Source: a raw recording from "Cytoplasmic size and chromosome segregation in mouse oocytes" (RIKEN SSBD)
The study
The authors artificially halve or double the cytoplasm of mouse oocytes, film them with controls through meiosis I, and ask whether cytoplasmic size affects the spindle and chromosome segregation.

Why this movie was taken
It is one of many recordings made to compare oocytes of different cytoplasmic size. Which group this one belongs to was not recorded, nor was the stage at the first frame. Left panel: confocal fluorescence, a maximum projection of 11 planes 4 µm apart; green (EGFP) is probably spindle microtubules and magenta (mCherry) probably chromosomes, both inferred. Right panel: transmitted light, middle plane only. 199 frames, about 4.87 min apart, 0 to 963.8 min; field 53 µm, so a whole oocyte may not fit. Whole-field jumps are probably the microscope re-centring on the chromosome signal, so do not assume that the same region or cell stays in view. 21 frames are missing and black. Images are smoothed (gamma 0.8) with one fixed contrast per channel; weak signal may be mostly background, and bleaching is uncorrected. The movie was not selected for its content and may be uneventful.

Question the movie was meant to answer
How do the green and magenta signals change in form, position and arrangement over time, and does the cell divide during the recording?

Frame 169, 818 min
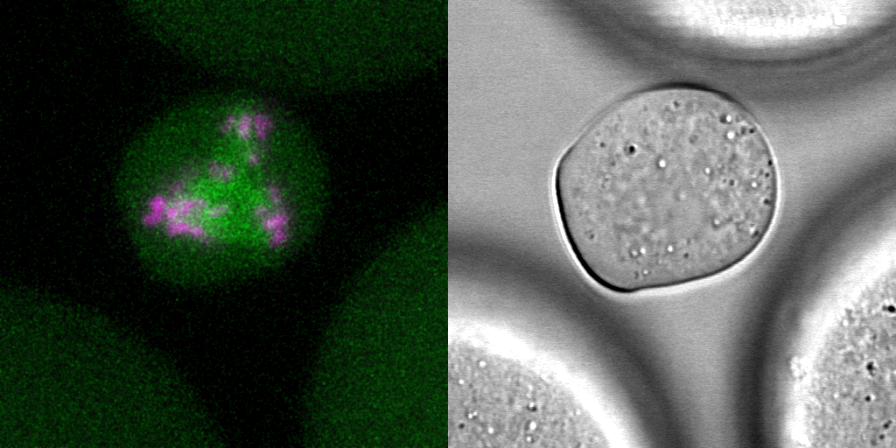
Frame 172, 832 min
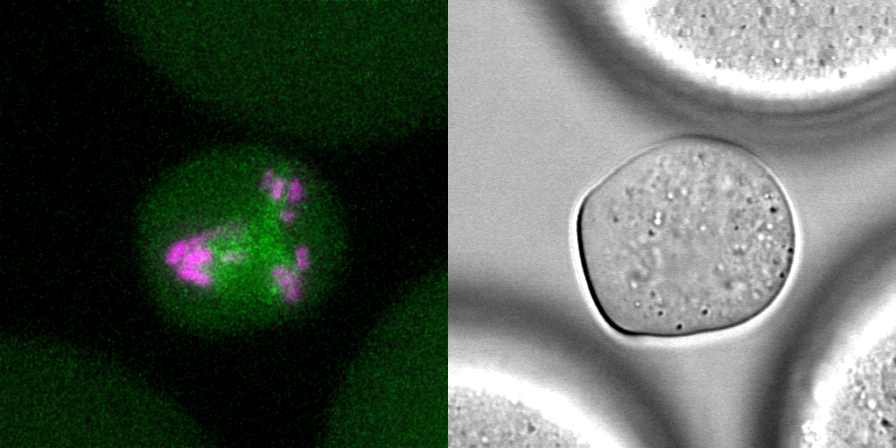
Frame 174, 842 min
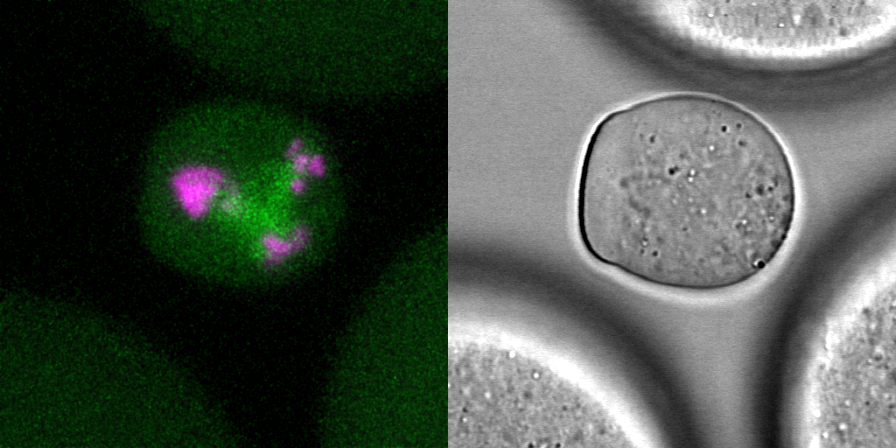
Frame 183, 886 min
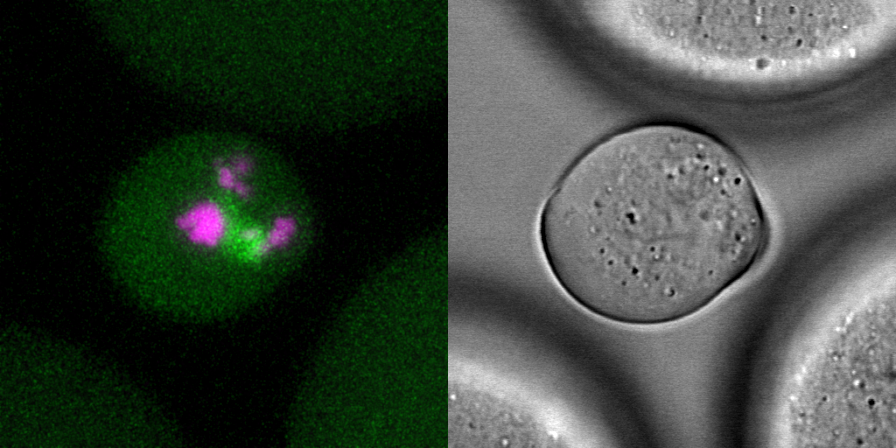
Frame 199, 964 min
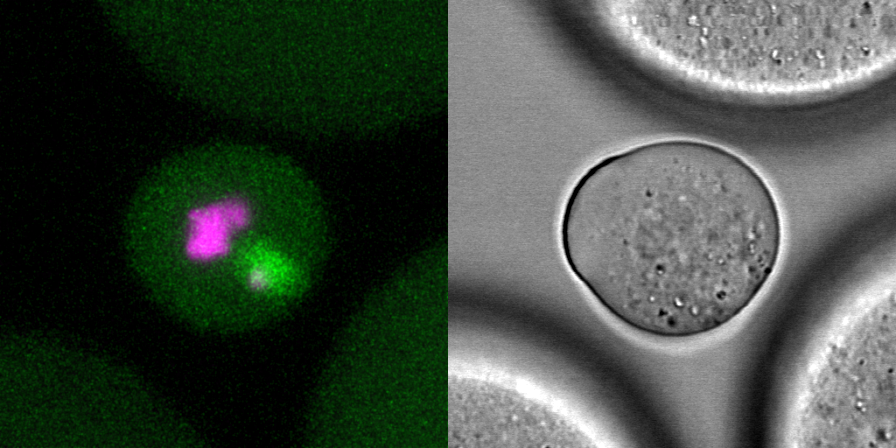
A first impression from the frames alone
Only one of three chromosome groups fuses into a compact bright mass. Seen: the chromosomes sort into three groups by 818 min. The group next to the flat cortex becomes a wedge at 832 min and a dense mass by 842 min, while the other two still show separate bodies at 842–886 min. Established: condensation is usually thought of as set by cell-wide kinase and phosphatase activity. Inference: either something local acts here (cortical proximity, loss of microtubule attachment, a locally different chromosome surface), or this group simply holds most of the chromosomes and overlaps more. If local, the cytoplasm of one polar body is not uniform in how it controls chromosome clustering.

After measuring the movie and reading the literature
Biggest chromosome group in polar body clumps first
In one mouse polar body whose chromosomes lay in three groups on a three-armed spindle, the largest group drew together into one dense mass while the two small groups still showed separate bodies in most frames for roughly another 45 minutes or more; why is not known.

No cause could be tested here: the movie has no kinase, kinetochore, actin or envelope marker, no raw stack, and only one polar body shows the event (0 of 3 other movies). What follows is a description of that one cell.

At about 800 min its chromosomes lie in three groups on a three-armed spindle. The left group then becomes one dense mass while the others still show separate bodies in most frames. Measurement supports this. With brightness capped, the left group's radius falls by 29%, from 2.83 to 2.00 um, and its five to eight bodies become one in all eight usable frames from 852 to 891 min, with similar total signal. The right group does not shrink over that time. The top group shrinks by about 13%, and both small groups occasionally read as one body, so the contrast is one of degree.

Several points narrow the first description. The left group was gathering before the two missing frames, so there was no sudden switch at 832 min. The right group reads as one body from 901 min, although its area hardly changes and focus may help. The top group joins the mass. This is delayed clustering, not a lasting difference. The left group was no nearer the cell edge than the others and stayed compact far from it. It is also the largest, about 3.3 times either other, and overlap makes large groups look denser.

Could the projection have produced it? Brightening or blurring the earlier frames never shrank the group, though strong blur could merge its bodies in two frames. A tilt along the viewing axis cannot be ruled out directly, but the group stayed small as the cell changed shape.

Over the same period spindle signal falls to about a quarter by 901 min, with rebounds at 871 and 920 min. The left group moves away from the spindle centre and later returns to it without loosening. Its contraction starts before the spindle signal falls and before its microtubule arm disappears. Loss of microtubules, or distance from them, is therefore a poor trigger. I favour ordinary clustering at M-phase exit, seen first in the group that gathered most chromosomes; degeneration is the main alternative.

Anaphase I is an imperfect control: paired groups compact nearly in step in two of four movies and differ in two, perhaps through depth.

The source abstract does not mention this; the full paper was not seen. Clustering at exit is known, as is position-dependent timing of mitotic exit within one cell. What is left is a single, unreplicated case in a polar body. Raw stacks and more such polar bodies would show whether group size alone sets the order.

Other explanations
1. Number and overlap only (about 25%; a contributor in any case). For: L has about 3.3 times the signal; simulated 12-body groups at equal packing look up to about 1.45 times brighter than 4-body groups (bodies too small, direction only). Against: L itself was loose at similar signal at 166-169; radius fell 29%.
2. Tilt, depth or focus (about 10%). Against: brightening L's loose frames by up to 1.8 times increased area, and blurring never reduced it, whereas L's area fell. Blurring alone could make the body count fall to one in 168 and 169, so the count by itself is not proof. Tilt towards the viewing axis could shrink the projected radius; it was not excluded directly because stacks are not available, but L stayed small through 176-191 while the cell and groups moved.
3. Cortical proximity (about 5%). Against: L no closer to the edge, and compact away from it. For: a bulge lay on R's side when R rounded. Actin untested.
4. Degeneration/pyknosis (about 20%, may overlap with exit). For: no completed division and final collapse to one mass. Against: smooth cell outline, spindle remnant persists. No death marker.
5. Detachment from microtubules as trigger (about 10%). Against: order of events and return to the remnant.
Rivals overlap, so figures do not add up to one.

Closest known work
Nearest opened: PMC6706241 (passages): in Drosophila and human cells, mitotic exit depends on chromosome separation through midzone Aurora B and Cdk1, with highest Cdk1 activity on incompletely separated chromosomes. Same: position can time exit within one cell. Differs: bipolar somatic anaphase; decondensation and envelope reformation rather than clustering. What is left as new: three unequal groups in one polar body clustering out of step, n = 1, mechanism untested.
PMC8786303 (passages opened): review of Ki-67 and chromosome clustering at exit. Same: bodies coalesce. Differs: no asynchrony, no polar body.
PMC7253481 (passages opened): same research group; EGFP-Map4 and H2B-mCherry in mouse oocytes; supports the marker guess only.
PMC3849472 (not opened; abstract opening): pig polar body chromosomes can complete meiosis II in an enucleated egg. Differs: transfer experiment.
PMC2289843 (not opened; abstract opening): multipolar cancer divisions distribute chromosomes unequally. Differs: cell type, no compaction timing.
Searches on polar bodies found no match; only titles and abstracts of open papers are searched.

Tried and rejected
Number alone: rejected as complete, kept as contributor. First simulation had noisy thresholds and too-small groups; the repeat still has bodies about 2.3 times too small, so only its direction is used. Cortical distance: no special proximity. Microtubule loss or spindle distance as trigger: timing does not fit. Brightening and defocus control added: cannot shrink area, but strong blur can merge bodies. Absolute brightness between groups: not relied upon. Anaphase I synchrony control: mixed, 2 of 4 in step. Two last searches were refused at the limit.

